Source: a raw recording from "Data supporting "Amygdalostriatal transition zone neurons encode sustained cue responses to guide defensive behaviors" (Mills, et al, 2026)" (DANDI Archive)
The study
The authors image neurons of the amygdalostriatal transition zone (ASt), between the amygdala and the tail of the striatum, in freely moving mice to ask how they represent threat and reward cues and how this relates to defensive behaviour.

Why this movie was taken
It is one trial (imaged trial 5 of 31) from a collection covering Drd1a or Drd2 neurons, paired and unpaired tones, and contextual fear conditioning; it was not chosen for what it shows. Male Drd1a-Cre mouse 6882 had learned one reward tone and one shock tone. A head-mounted one-photon Miniscope records a calcium indicator (unnamed) that brightens with activity. Left: fluorescence, mostly out-of-focus glow. Right: change from each pixel's 30th-percentile baseline, smoothed, diffuse background and sensor stripes removed; active cells appear as bright spots, paired light and dark edges are residual motion. The change scale is narrow (-0.1 to +1.0 raw units), so noise is visible. 159 frames, 0 to 21.06 s, two raw frames averaged each (about 0.13 s); motion-corrected by the authors; no spatial scale. Shock tone starts at 8.6 s (nominally 10 s); shock delivery not logged; reward port 14.3 to 14.7 s. Tracked speed is highest at about 15 to 17 s and 18 to 20 s.

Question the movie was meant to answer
Does the activity of Drd1a-expressing ASt neurons change around the shock-predicting tone, and if so when and in which spots?

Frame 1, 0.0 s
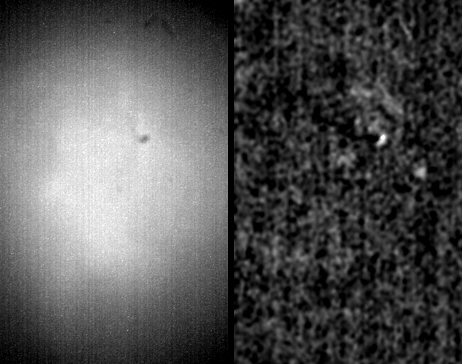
The Drd1a-expressing neurons of the ASt are probably mostly GABAergic spiny projection neurons, as in neighbouring striatum. Elsewhere in striatum, such cells rest at a hyperpolarised potential and fire little until converging excitatory inputs, from cortex, thalamus or amygdala, depolarise them together. Dopamine acting on D1 receptors raises their excitability through cAMP and PKA, and pairing it with such input can strengthen the active synapses, which is how a tone could come to drive particular cells. Spiking lets calcium in through voltage-gated channels, and the indicator reports that entry over a few tenths of a second to seconds, so it follows bursts better than single spikes. This trial asks whether a learned shock tone, due at 8.6 s, recruits these neurons, and which ones.

Before the tone, the population looks largely quiet: most of the field stays at noise level above its own baseline, though sparse firing could go undetected. One compact spot, set apart from the dark speck, is moderately raised and may be a soma with ongoing or decaying calcium. The brightest point is less trustworthy, because it hugs the fixed dark speck and is paired with a dark edge, as a slight tissue shift would produce.

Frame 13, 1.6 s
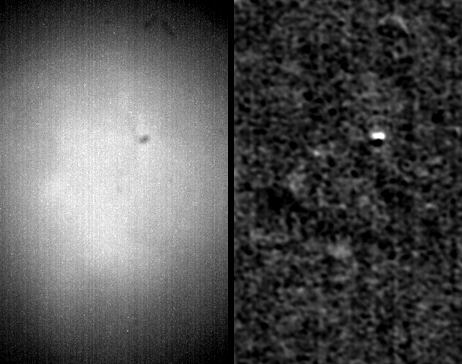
One neuron appears to be clearing calcium from an earlier burst. The compact spot noted at the start holds for about half a second, weakens by 1.1 s and is lost in the noise by 1.6 s. That smooth decline in a fixed place fits a soma whose firing has stopped, with pumps and exchangers removing calcium while the indicator unbinds, and it supports the earlier reading of this spot as a cell.

A broader, dimmer patch beside the dark speck also subsides, mostly after 1.3 s. It could be summed light from deeper cells or neuropil, or a small focus change. A faint point elsewhere lasts from about 0.8 s, and a soft patch is just visible at 1.6 s; both are too weak to call active cells.

The pair at the speck swings around it, nearly vanishes at 0.8 s, then returns stronger, as brain movement would produce. So before the tone, activity looks sparse and unsynchronised.

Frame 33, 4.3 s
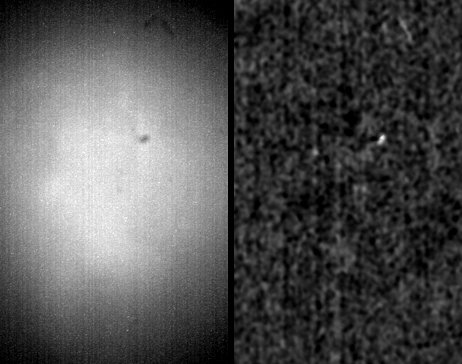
A second neuron, or a small out-of-focus cluster, probably has a brief calcium transient here, well before the tone. A soft patch away from the dark speck is barely visible at 2.0 s, clear at 2.5 s, still present in the same place at 2.9 s, weaker at 3.3 s and gone by 3.9 s. A quick rise and slower loss would fit a short burst followed by calcium clearance; its blurred outline suggests a source below focus. Tissue also shifts as the patch appears, but the patch then fades while the displaced edge at the speck persists, so movement alone explains it poorly.

The soft patch first noted at 1.6 s persists at 2.0 s and largely fades by 2.5 s, so it may have been another weak transient. The faint fixed point mostly stays visible without a clear rise and decay, so it remains unproven as an active cell. These sources peak at different times, consistent with sparse spontaneous firing rather than a shared drive.

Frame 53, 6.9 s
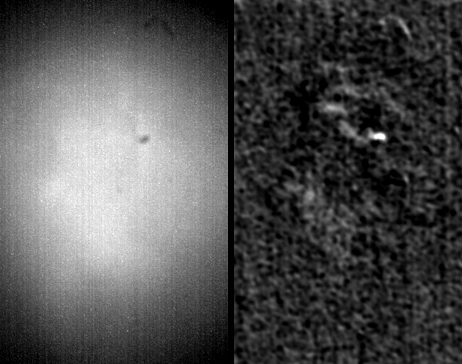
A deep group of Drd1a neurons probably has a calcium transient from about 5.3 s, before brain movement takes over. A broad patch in the brightest tissue rises over 0.3 to 0.4 s, peaks at 5.6 to 5.9 s while the dark speck is still steady, and has lost about half its gain by 6.1 s. That quick rise and slower loss suit summed calcium from several blurred cells or their dendrites firing together. The tone is still seconds away, so the activity would be spontaneous or tied to small unlogged movements.

From 6.0 s the bright edge at the speck turns to a new orientation, and curved bands strengthen nearby, with dark areas beside them. Shifting vessel borders or a small focus change would produce this. The patch lingers, weaker and more scattered, to 6.9 s, and its shape is no longer reliable. One short band brightens gradually over the same time; its elongated form and dark neighbour make movement likelier than a firing cell.

The faint fixed point dips by 4.9 s, returns briefly at 5.3 to 5.5 s and is lost by about 5.7 s. That flicker could be weak repeated firing, but it stays too faint to prove a cell.

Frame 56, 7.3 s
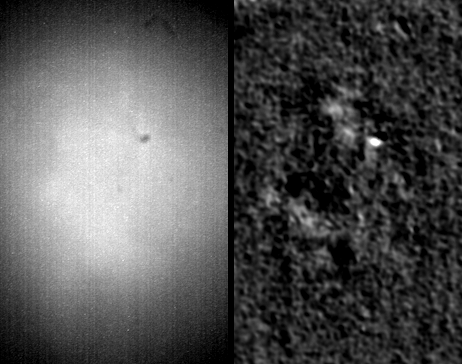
The brain probably shifts abruptly under the lens between 7.1 and 7.2 s, still more than a second before the tone, so this is not a cue response. Within one frame the bright edge swings to the opposite side of the dark speck, the curved band at the distant vessel-like border breaks up, and large dark areas open in the brightest tissue, deepening by 7.3 s. Calcium does not leave cells that fast: pumps and indicator unbinding take longer, as the first neuron's fade showed. The summed fluorescence of the whole field also stays level, so the dark areas are unlikely to mean that Drd1a cells were broadly inhibited.

What is left of the earlier broad patch gathers slightly at 7.1 s, then changes shape and lies against a dark area. Residual calcium in deep cells may remain there, but displacement or refocusing now sets its outline. The short band near the speck also reshapes with the jolt, supporting movement. A head movement is a likely cause, and movement-related firing could be hidden beneath it.

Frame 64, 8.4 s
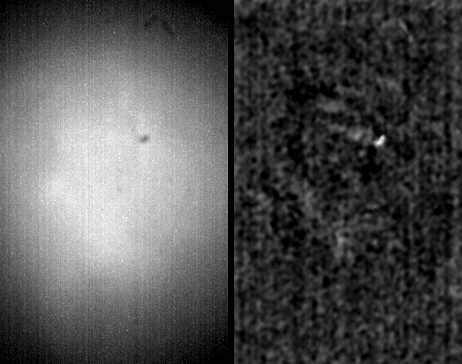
The brain probably settles back under the lens, leaving the Drd1a population with little detectable activity just before the tone. The speck stays at its displaced position through 7.5 s and is most of the way back by 7.7 s, so the jolt lasts about 0.4 to 0.5 s. The large dark areas fade together over the same steps as the bright edge at the speck shrinks. This joint reversal supports tissue displacement over inhibition: separate cells would be unlikely to regain calcium signal so synchronously.

The soft patch farther from the speck outlasts the reversal and fades gradually from 7.7 to 8.3 s. Calcium clearing from a deep cell or cluster could do this, but its elongated shape and dark neighbour also fit slow resettling of a vessel border. The edge at the speck re-forms at a new angle, so the tissue has not fully returned. A faint patch in the brightest tissue at 8.4 s is too weak to call a cell, but it precedes the tone and should not be counted as a cue response.

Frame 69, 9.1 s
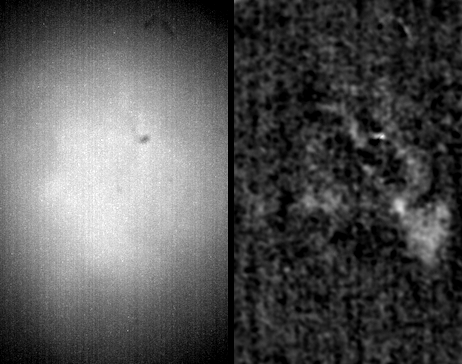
The shock tone is followed by a rise in Drd1a calcium signal across the whole field, the first clearly shared activity in this trial. At 8.7 and 8.8 s, just after tone onset, the signal is at or barely above its earlier level. By 8.9 s total fluorescence is climbing, and by 9.1 s it is about 1.5% above the pre-tone level. The gain is larger in a broad patch well away from the dark speck; a compact spot at its edge, a curved band reaching back toward the speck and a weaker patch in the brightest tissue rise with it.

A lag of about 0.3 s fits auditory input from thalamus, cortex or amygdala driving spikes, plus the indicator's rise time. In the neighbouring tail of the striatum, D1 neurons of threat-conditioned mice respond at tone onset [PMC12139847]. The compact spot is the best candidate for a soma; the broad patch is probably summed light from deeper cells and neuropil. The speck moves by only a fraction of a pixel, and similar shifts earlier did not light this patch, so displacement cannot account for it; a focus change is harder to exclude. Tracked speed is low. One trial cannot separate learned threat from sound or orienting.

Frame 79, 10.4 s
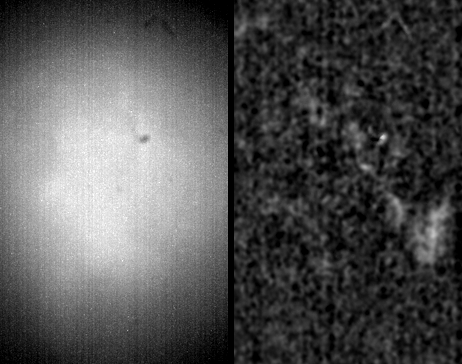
The Drd1a response after the tone peaks at about 9.2 to 9.5 s and then decays, so the drive is probably brief. At its peak the field as a whole is about 1.7% brighter than before the tone and the broad patch about 4% brighter; so uneven a gain argues against a simple change in illumination. The patch then declines smoothly, with a time constant near 1.4 s, and keeps about half its gain at 10.4 s. That course fits calcium clearing from deep cells and neuropil after a burst. In the tail of the striatum, threat-conditioned D1 neurons likewise peak in the first 2 s of the tone and return to baseline by about 5 s [PMC12139847]. The weaker patch in the brightest tissue fades earlier, by about 10.0 s.

By 9.3 s the spot I called the best soma candidate has merged into a thin, winding line running toward the speck, so it is probably not a cell body. That line resembles a vessel border, with dark tissue beside it, and another border far away sharpens too, so a small displacement or refocusing contributes locally. It does not explain the patch: shifts of this size before the tone produced no such signal, and tracked speed stays low. Group activity is likely, but no individual responding neuron is resolved.

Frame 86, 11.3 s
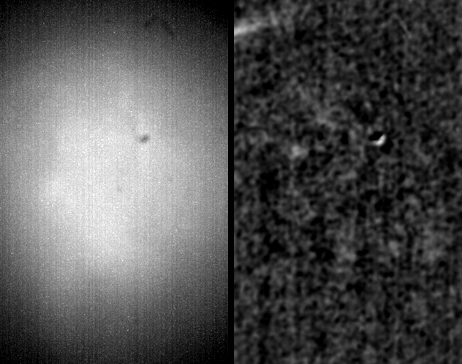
The regional Drd1a signal finishes decaying here, as expected if the cells fired briefly and are now clearing calcium. The broad patch keeps dimming smoothly, from about half its peak gain at 10.4 s to under a fifth at 11.3 s, without a step or plateau, so there is no sign of renewed firing. Field-wide fluorescence also eases back toward its pre-tone level. The winding line beside the speck weakens from 10.5 s and is lost by 10.9 s as the speck's bright edge strengthens. That part is better explained by a slight tissue shift, but the patch passes through it with no break.

An elongated band at the far margin brightens slowly as the patch fades. It builds over more than a second at the edge of the field, unlike the fast response in the patch, and could be a border moving into view rather than a cell. A small compact spot in the brightest tissue begins to rise at about 11.1 s and is clear by 11.3 s. It could be a soma starting a transient, but needs to persist to count.

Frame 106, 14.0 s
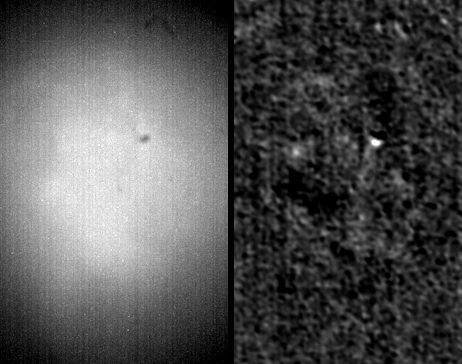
One Drd1a neuron now fires strongly, giving the clearest single-cell event so far. The compact spot seen at 11.3 s persists, brightens through 11.7 s and holds a plateau from about 12.1 to 13.1 s. The plateau is present in the underlying fluorescence as well, so it is not just display saturation; repeated spikes renewing calcium entry would produce it. The cell stays in place and compact while the edge at the speck changes shape, so movement cannot easily explain its rise.

Its rise begins about 2.5 s after tone onset, too late for a simple onset response. Sustained tone drive, threat expectation, movement or spontaneous firing could explain it; shock cannot be judged because delivery was not logged.

The signal falls to about half its peak by 13.5 s and then stays near that level to 14.0 s. A drop in firing would start such a fall, while residual calcium or continued sparse spikes would hold it up. Dark areas open beside the cell over the same period while the field's total fluorescence hardly changes; they resemble the earlier jolt rather than inhibition and may distort the decay. A dim, rounded patch elsewhere is clearest from 12.3 to 12.7 s and may be deeper, weakly active cells.

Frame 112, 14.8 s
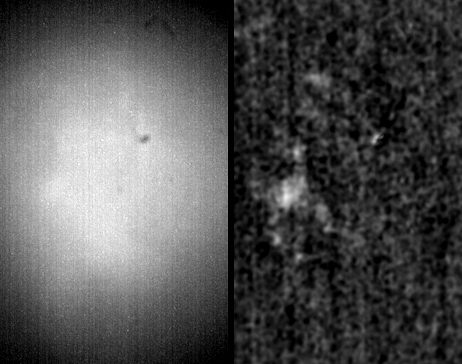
A regional group of Drd1a neurons probably becomes active as the mouse visits the reward port (14.3 to 14.7 s). A broad patch within the brightest tissue is doubtful at 14.4 s, clear at 14.5 s and stronger at each step to 14.8 s, when smaller spots appear around it. Such a build-up fits summed calcium entry from several cells and their dendrites. Total fluorescence over the field has not yet risen, so this is local activity, in different tissue from the response after tone onset. The speck's edge stays small and changes little from 14.4 s, so a large shift is unlikely, but the patch overlaps the former dark area, so refocusing could contribute. Reward seeking, the approaching faster movement or continuing tone drive could each supply the input; one trial cannot separate them. A second patch farther off peaks near 14.7 s and weakens by 14.8 s.

The dark areas are gone by 14.3 s, again too fast and too joined to be release from inhibition. The late-firing neuron still holds about half its peak signal at 14.8 s, so residual calcium or occasional spikes outlast the displacement.

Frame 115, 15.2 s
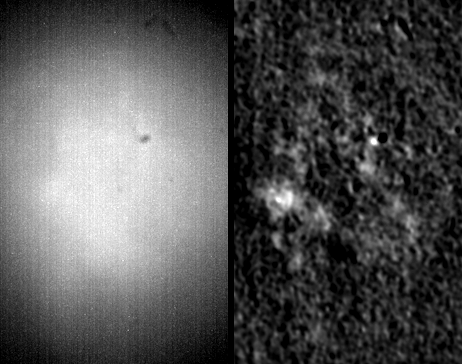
The Drd1a group that began to light up around the port visit reaches its strongest signal as the mouse starts to move faster, and a broader rise now joins it. The broad patch jumps at 14.9 s, stays high at 15.1 s and is smaller and dimmer by 15.2 s, while the elongated patch beside it also strengthens at 14.9 s and then holds. Because the build-up started about half a second before the tissue clearly shifted, calcium entry into several cells remains the likelier cause of the rise. Total fluorescence over the field starts up only at about 14.9 s and is nearly 2% above its earlier level by 15.2 s, so the local group leads and the rest of the Drd1a tissue probably follows. In dorsal striatum, D1 neurons are active during locomotion [PMC10435545], so leaving the port or speeding up could be the drive here.

The later detail is harder to read. From 14.9 s the speck's light and dark edges strengthen, and by 15.1 s a distant vessel-like border sharpens and dark areas open. The compact bright point at the patch's edge from 15.1 s could be a soma, but displacement may be reshaping the patch. The soft patches near and beyond the speck at 15.2 s arise during both the shift and the field-wide rise, so they cannot be assigned.

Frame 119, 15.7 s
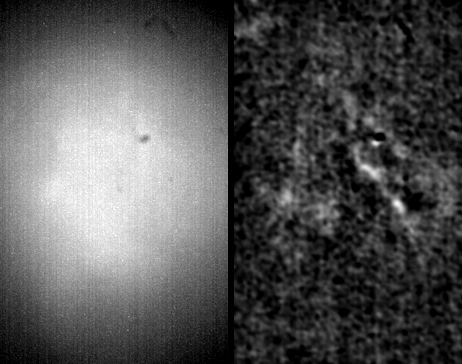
The local Drd1a group from the port visit quiets while the field as a whole keeps brightening, so different Drd1a tissue probably dominates once the mouse is running. The port patch dims at each step from 15.2 s and is a remnant by 15.7 s. That graded loss fits calcium clearance after firing drops, so this group does not track running speed in any simple way. Total fluorescence does rise with the run, to about 2% above its pre-port level at 15.6 s. Summed calcium in many deep cells and neuropil could do this, with blood flow or focus as possible contributors. The compact point I thought might be a soma fades into the patch and is never resolved as a cell.

Meanwhile the soft patches near and beyond the speck sharpen and join into a winding line, its far part gaining a dark flank from 15.5 s as the speck's edge rotates and shrinks. This looks like a vessel border made visible by brain movement or by brighter tissue around it, not a row of neurons recruited by running. It resembles the line that appeared after tone onset, so movement may have contributed to that line too.

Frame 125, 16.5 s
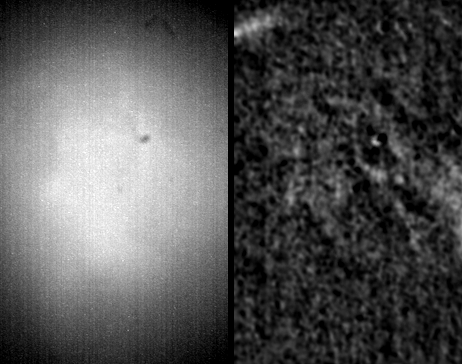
The field-wide Drd1a signal passes its peak and declines while the mouse is still running fast, so it does not simply follow speed. Total fluorescence stays near its high level to 16.0 s and has lost about a third of its gain by 16.5 s, as slow calcium clearance would produce once firing slackens. No single neuron can be shown to join in.

Brain movement shapes much of the finer detail. The winding line near the speck stays continuous to 16.3 s, thins, and breaks into faint fragments by 16.5 s as the speck's bright edge shrinks and turns. Line and speck changing together fits a vessel border resettling rather than calcium clearing from a row of cells. The core of the port-visit group keeps fading at each step. Thin, branching streaks cross its area at 15.9 and 16.0 s, then blur and dim; they suggest vessel borders rather than renewed firing.

Bands at two opposite margins strengthen toward 16.5 s, probably through a tilt or shift of the tissue, although deep activity beneath the broader one remains possible. A small spot beside the breaking line is too brief to call a soma.

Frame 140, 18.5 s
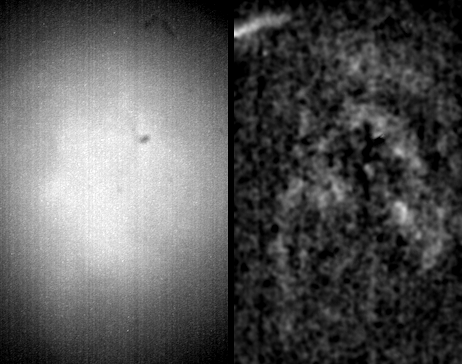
The Drd1a population goes quiet while the mouse is almost motionless, then brightens across the whole field as the mouse bolts. Tracked speed is lowest from about 16.9 to 17.9 s, although the tone should still be on; that could be freezing or only a pause. Total fluorescence drifts down over this time, the broad band at the near margin fades, and the last pieces of the winding line disappear.

Between 18.4 and 18.5 s, about 9.8 s after tone onset, total fluorescence jumps by some 2.5%. Patches appear in the brightest tissue, in an arc around the speck and farther along that side, with one denser spot. So broad and fast a gain fits one strong input reaching many Drd1a cells at once. A shock near the tone's nominal end is a likely cause but is not logged; in the tail of the striatum foot shock activates D1 neurons [PMC12139847]. Escape running or its motor command could also drive it.

The dark branching streak beside the speck may be a vessel, which would look dark when the tissue around it brightens. The speck hardly moves, so displacement is a minor part, though a focus change could alter the pattern. The dense spot needs to persist before it counts as a soma.

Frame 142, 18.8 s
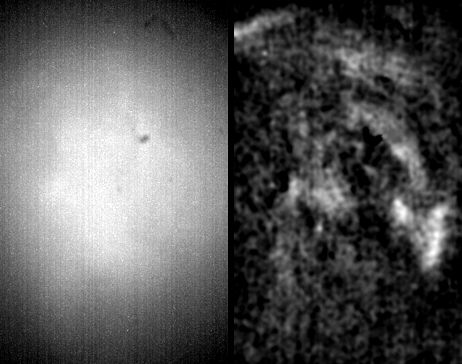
The whole-field Drd1a response reaches its peak here, the largest of the trial, as the mouse bolts. Total fluorescence is about 4% above its earlier level by 18.7 to 18.8 s, more than twice the gain after tone onset, and the far side gains about 6%. Strong common input to many cells, adding calcium faster than it clears, would produce this. The patches from 18.5 s strengthen with it: the arc around the speck becomes continuous, the patch in the brightest tissue fills in, and an elongated area at the far side rises most. If the tone lasts exactly 10 s, the rise began just before its end, so tone offset is an unlikely sole trigger; a shock overlapping the tone's end, or the burst of running, fits better. Neither can be confirmed here.

The dense spot persists but becomes elongated, beside the far area across a dark gap, so it may be a cluster or a vessel border rather than one soma. The speck's bright edge is lost as the dark streak breaks up, but its shift is a small fraction of a pixel, far too little to raise light across the field. The layout closely recalls the pattern after tone onset, and the far side lies in the same place. The same Drd1a territory therefore probably answers both events.

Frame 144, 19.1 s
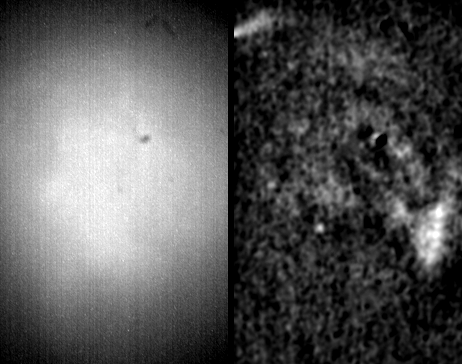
The field-wide Drd1a response starts to subside here, leaving the far side and one small neuron as its brightest remnants. Total fluorescence has lost about a third of its gain by 19.1 s. The arc around the speck and the patch in the brightest tissue dim at 18.9 s and are faint and broken by 19.1 s, while the far area stays at its highest level and fills out. Such a split suggests that drive to the far-side group was stronger or lasted longer. The speed of the arc's loss, along with the new bright edge at the speck and the shortened marginal band, means that tissue movement probably also reshapes the arc. The elongated dense spot fades as well, which argues against a steadily firing soma.

A small, round spot below the fading central patch starts to rise at about 18.7 s, is brighter at 18.9 s and holds its place at 19.1 s. This is probably one neuron's transient. It begins just after the field-wide jump, so the same input, whether shock, escape running or the tone's end, is a natural candidate, though chance cannot be excluded.

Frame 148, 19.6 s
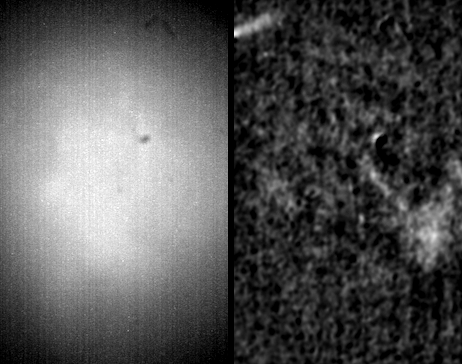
The small neuron below the central patch probably stops firing and clears its calcium. Its spot dims in place from 19.2 s, is weak by 19.5 s and is nearly lost at 19.6 s. Most of this fade comes before the larger tissue shift, so a brief transient remains the best reading.

The far-side group loses drive too. Its area dims step by step from 19.2 to 19.6 s while the mouse is still in its fast run, and the whole field dims with it. That graded loss fits calcium clearance after one strong burst and shows that running alone does not keep these cells active.

At 19.6 s the area looks broader and more diffuse, just as the winding line returns beside the speck and runs toward it, and the speck's bright and dark edges strengthen. A line beside a dark streak again suggests a vessel border changed by displacement or refocusing. The area's brightness continues its smooth decline through this change, so movement alters its outline and draws the line but does not create the regional signal.

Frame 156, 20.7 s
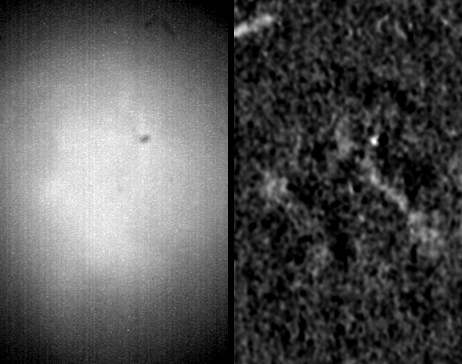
The far-side Drd1a group probably receives little further drive as the second fast run ends. Its broad patch keeps over half its peak gain at 19.7 to 20.0 s, while its outline contracts, then dims to about a third at 20.7 s. That slow decline fits calcium clearing from deep cells and neuropil, and total fluorescence over the field returns close to its level before the jump. The contraction comes as the tissue makes its largest lateral shift of the trial, so displacement probably changes the patch's shape more than its overall brightness.

The winding line sharpens to about 20.1 s with a dark flank and fades only partly by 20.7 s, while the speck keeps its paired edges. A second thin line shows briefly in the brightest tissue at 20.1 to 20.3 s. Linked, branching lines like these are better explained by vessel borders than by firing cells.

A soft patch at the edge of the brightest tissue becomes clearer from 19.7 s and persists, so weak activity in deep cells is possible. A tiny fixed point near the line stays faint without a clear transient, so it remains unproven as a soma.

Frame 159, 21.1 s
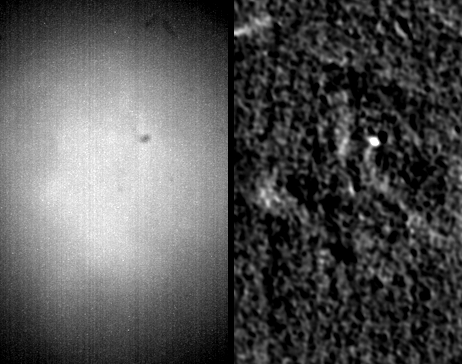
The Drd1a population probably ends the trial with little new firing, while the brain is still shifting slightly under the lens. The far-side patch keeps dimming toward noise, as slow calcium clearance would produce, while the winding line breaks up over the same steps and the speck's bright edge grows as the tissue resettles. A streak in the tissue beside the speck and a shorter one below it sharpen by 20.9 s; both are elongated, and the shorter has a dark side, which suits displaced borders better than somata. The soft patch at the edge of the brightest tissue persists, so weak deep activity remains possible. The coarser noise at 21.1 s, probably from less smoothing at the recording's end, makes its apparent brightening uncertain.

Across this trial, the Drd1a population as a whole responds briefly after tone onset and more strongly at about 18.5 s, and one neuron fires late in the tone. The neuron from 11.1 s is the only strong, sustained single-cell response. The two regional responses share a far-side territory and are too large and too even in their decay for the small tissue shifts to explain. One trial cannot tie any of them to learned threat.

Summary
Drd1a neurons of the ASt are probably mostly GABAergic projection cells that stay quiet until converging inputs depolarise them; spikes then admit calcium, which the indicator reports with a lag. Before the tone, activity was sparse: one cell-like spot faded by 1.6 s, and deeper sources rose and fell at 2.0 to 3.9 s and from 5.3 s. Abrupt brain movement explains the dark areas at 7.2 to 7.6 s better than inhibition does, since total fluorescence did not change. After tone onset the whole field brightened from 8.9 s, by about 1.7% on average and 4% in a far-side patch, peaked at 9.2 to 9.5 s and decayed smoothly with a time constant near 1.4 s. One compact neuron rose from about 11.1 s, plateaued at 12.1 to 13.1 s and still held half its peak at 14.8 s. A local group rose from 14.4 to 15.1 s around the port visit, followed by a field-wide rise as the mouse ran. After a nearly motionless second, the field jumped by about 4% from 18.4 to 18.8 s, as the mouse bolted, then decayed.

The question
Yes, activity changes around the shock tone, at three times. First, Drd1a signal rises across the field about 0.3 s after onset, most in a far-side patch. Earlier tissue shifts of the same size did not light that patch, and displacement does not predict its pattern, so movement is a poor explanation; focus or blood-flow effects are harder to exclude. Second, a single compact neuron starts about 2.5 s after onset. Third, the largest response comes about 9.8 s after onset, strongest in the same far-side patch, with a small neuron below the central patch joining in. A shock is likely but unlogged; escape running begins at about the same time. In two other trained mice of this dataset a field-wide jump also came roughly 9.7 to 10.4 s after tone onset; one unpaired mouse showed none and another only a small rise. The tone-onset rise was small in the other trained mice, and one unpaired mouse had a brief blip, so this trial cannot show that the onset response is learned.

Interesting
1. The far-side territory answers both tone onset and the event at 18.5 s. It could hold cells in which the tone has come to recruit shock-responsive Drd1a neurons: in the tail of the striatum, threat-conditioned D1 neurons respond to both tone onset and shock [PMC12139847]. I am fairly confident that the signals are real and share a place, but not that they come from the same cells. Log the shocks, compare with shock omission and unpaired tones, and resolve the cells with two-photon imaging.

2. The late neuron's plateau could mean sustained firing as threat expectation builds, or delayed recruitment by behaviour. I am fairly sure it is a cell, but unsure of the cause. Check whether it recurs at this delay across shock-tone trials but not reward-tone or unpaired ones.

3. The group near the port brightens about half a second before the field-wide rise and dims while running continues. It could signal reward seeking or movement initiation rather than speed; confidence is moderate to low. Align its traces to port entries and run onsets outside tones.

4. The winding line recurs after tone onset, during running and near the end, and a dark branching streak appears at 18.5 s. Vessel borders shown up by displacement, refocusing, dilation or brighter surroundings are likely. Image a calcium-insensitive fluorophore in the same cells, with dye-labelled vessels, during the same behaviour.

